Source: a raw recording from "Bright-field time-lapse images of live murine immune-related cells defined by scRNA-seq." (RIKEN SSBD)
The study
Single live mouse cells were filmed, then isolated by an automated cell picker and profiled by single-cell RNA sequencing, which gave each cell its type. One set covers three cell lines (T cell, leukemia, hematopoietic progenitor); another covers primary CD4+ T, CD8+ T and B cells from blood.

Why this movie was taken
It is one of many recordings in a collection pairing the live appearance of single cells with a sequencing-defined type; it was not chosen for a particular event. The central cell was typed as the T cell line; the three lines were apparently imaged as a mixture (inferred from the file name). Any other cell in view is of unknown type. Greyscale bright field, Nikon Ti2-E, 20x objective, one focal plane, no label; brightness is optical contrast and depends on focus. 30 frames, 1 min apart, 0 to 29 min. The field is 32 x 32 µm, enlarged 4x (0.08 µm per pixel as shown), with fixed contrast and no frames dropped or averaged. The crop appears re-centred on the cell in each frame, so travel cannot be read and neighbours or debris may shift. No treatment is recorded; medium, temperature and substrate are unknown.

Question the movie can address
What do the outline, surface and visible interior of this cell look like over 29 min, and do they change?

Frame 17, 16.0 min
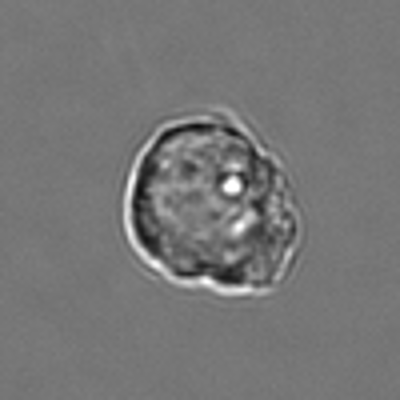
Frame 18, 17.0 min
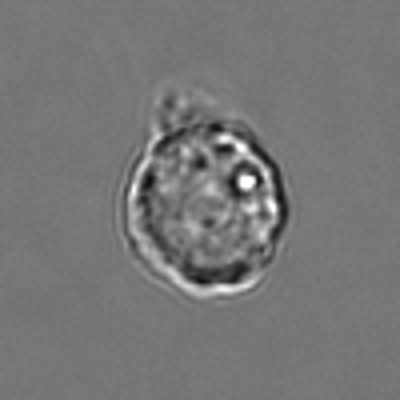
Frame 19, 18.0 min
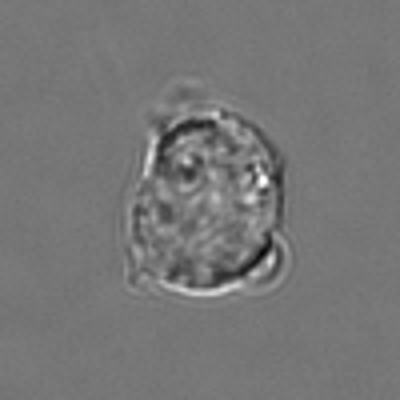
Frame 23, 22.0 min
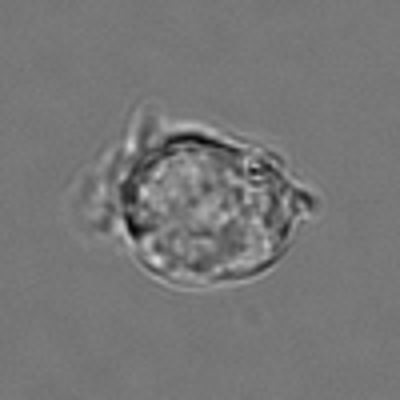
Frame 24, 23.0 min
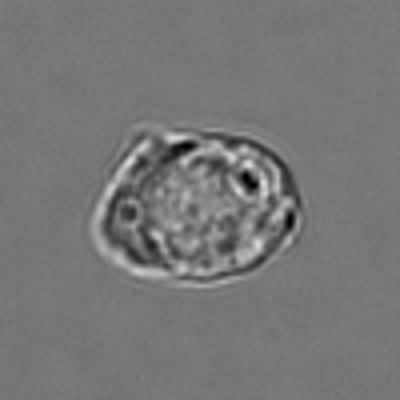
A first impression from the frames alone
The main protrusive zone travels around the cell for about 12 min, against the sense of the granule's drift. Seen: the largest extension is on the right at 16 min, at the top at 17 to 19, upper left at 20 to 21, left at 22 to 23, lower left at 25, and still in the lower-left region at 27 to 28 after basal pockets at 26. This is a counter-clockwise path of well over half a turn, with neighbouring sites used in succession. The refractile granule meanwhile stays on the right and drifts slightly clockwise, so simple turning of the cell does not carry the zone. The notes describe only the quarter turn from top to left. Established: in some blebbing cells a bleb can propagate around the margin (circus movement), because each new bleb tears membrane off the neighbouring cortex. Inference: this may be a slow, minute-scale version, perhaps mixed with actin ruffling. Caution: other sites were also active (lower-right pocket at 18, right point at 22, right lobe at 24), and choosing the largest site was a judgement by eye.

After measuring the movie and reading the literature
A T cell's bulging site shifts, perhaps randomly
In one of four filmed mouse T-line cells, the place that bulged most shifted from the top to the lower left over about 11 minutes, but this one-way travel was no more ordered than chance, in a test that could miss a real but irregular effect.

Directed circling is not shown. In the one window proposed, one-way travel does not beat shuffled frames, and no movie of six passes the ridge test once the choice of window is allowed for. The tests have limited power, so slow irregular travel is not excluded.

What is seen: a T-line cell about 14 um across puts out lobes and thin veils throughout. The largest protrusion is lower right at 16 min, near the top at 17-21 min, on the left at 22-23 min and lower left at 25 and 27-29 min. The continuous part spans 110-135 degrees. 'Well over half a turn' depends on one leap of 150 degrees in a minute. At 24 and 26 min the largest site is on the lower right instead.

The margin has memory: profiles one minute apart resemble each other more than shuffled ones in 6 of 6 movies. Direction is different. Net displacement gives p 0.46, asymmetry 0.29, sign-flip 0.25 and the ridge 0.055 to 0.22 by step limit. Allowing for window choice it is 0.63, and earlier windows of this movie drift the opposite way. A planted control recovered 120 degrees of travel in 27 of 40 runs when tight, but only 8 of 40 when jittered by 40 degrees.

Other T-line cells give windowed shifts as large, in either sense (-135, -215, +185 degrees). One, plate3_36, shows a clockwise asymmetry (p 0.032, not corrected for six movies); its elongated outline appears to turn, but I did not separate that from travel.

The case against turning is also weakened. The right granule drifts clockwise, but a second, dark granule on the left moves from about 112 to 185 degrees with the zone (hand-marked). If both are tracked correctly, their opposite senses argue against rigid in-plane rotation, but rolling or flow into the lobe remains open. Interior texture was too weak to decide.

Could processing produce it? Re-centring shifts the whole cell, and angles are taken from the body circle, so it is unlikely to create the sites. Cropping does remove any rotation or travel cue from the surroundings; one-minute sampling and one focal plane leave the links between sites, and veils above focus, unresolved. No frames were averaged.

Untested: bleb versus ruffle, and any tearing mechanism. The nearest paper opened describes Dictyostelium boundary waves at about 35 um/min (PMC3305346), over twenty times faster than the roughly 1.5 um/min here. T-cell blebbing is known. What remains is ordinary persistent protrusion; nothing new is demonstrated.

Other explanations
A) Rolling of the cell, or flow of its contents, carries part of the zone. For: the left granule moves with the zone in frames 19-24; both granules tend to sink in the image, which reads as opposite senses on the two sides; the frame 21-22 veil is out of focus. Against: the left granule also moves outward (x -1.4 to -5.7 um), as if entering the lobe. Polar texture correlation is at or below its null (0.38) for each step in frames 17-29, so it cannot decide. Needs a z-stack; cannot be run. About 20%.
B) A real circumferentially travelling protrusion (slow circus-like or actin wave). For: frames 18-24 move from 80-105 to 195 degrees mostly one way; ridge p 0.055; low power of the tests. Against: all other direction tests p 0.13 or more, window-corrected p 0.63, a plateau then a jump, and the opposite drift in earlier windows. Needs seconds-scale imaging to link neighbouring blebs; cannot be run. About 15%.
C) Re-centring, enlargement or segmentation artefact. Against: angles are measured from the inscribed body circle, the sites are visible by eye and mostly threshold-stable. About 3%.

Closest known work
Nearest opened: PMC3305346 (passages read). Dictyostelium boundary curvature and protrusive activity travel along the margin, about 35 um/min in non-adherent cells. Same: a protrusive zone moving along the margin of an amoeboid cell. Differs: organism, 4 s sampling, front-to-back waves rather than circling, over 20 times faster than the roughly 1.5 um/min implied here. Left as new: nothing demonstrated.
PMC7028084 (opened): abstract reports blebbing in primary T lymphocytes after partial Arp2/3 loss; same cell class; the passages searched had nothing on circling.
PMC2808253 (not opened, abstract): T cells bleb after nocodazole. PMC5762918 (not opened, abstract): ultrafast cortical waves in immune cells. PMC9337749, PMC3989058, PMC4749172, PMC4328143, PMC2705188 (opened): no relevant passage by the words searched. Circus movement is established knowledge; I reached no paper describing it.

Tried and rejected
First kymograph script returned nothing, rerun as a check. Interior texture correlation was too weak in the main movie, though it exceeds its null in most steps of plate14_48. The asymmetry statistic proved weak in the planted control, so its non-significant p values carry little weight. High-gain view saturated, not used. Several searches returned unrelated fields. Leukemia and progenitor movies are comparisons, not negative controls. My first draft said that no other movie had comparable travel; a check corrected this.

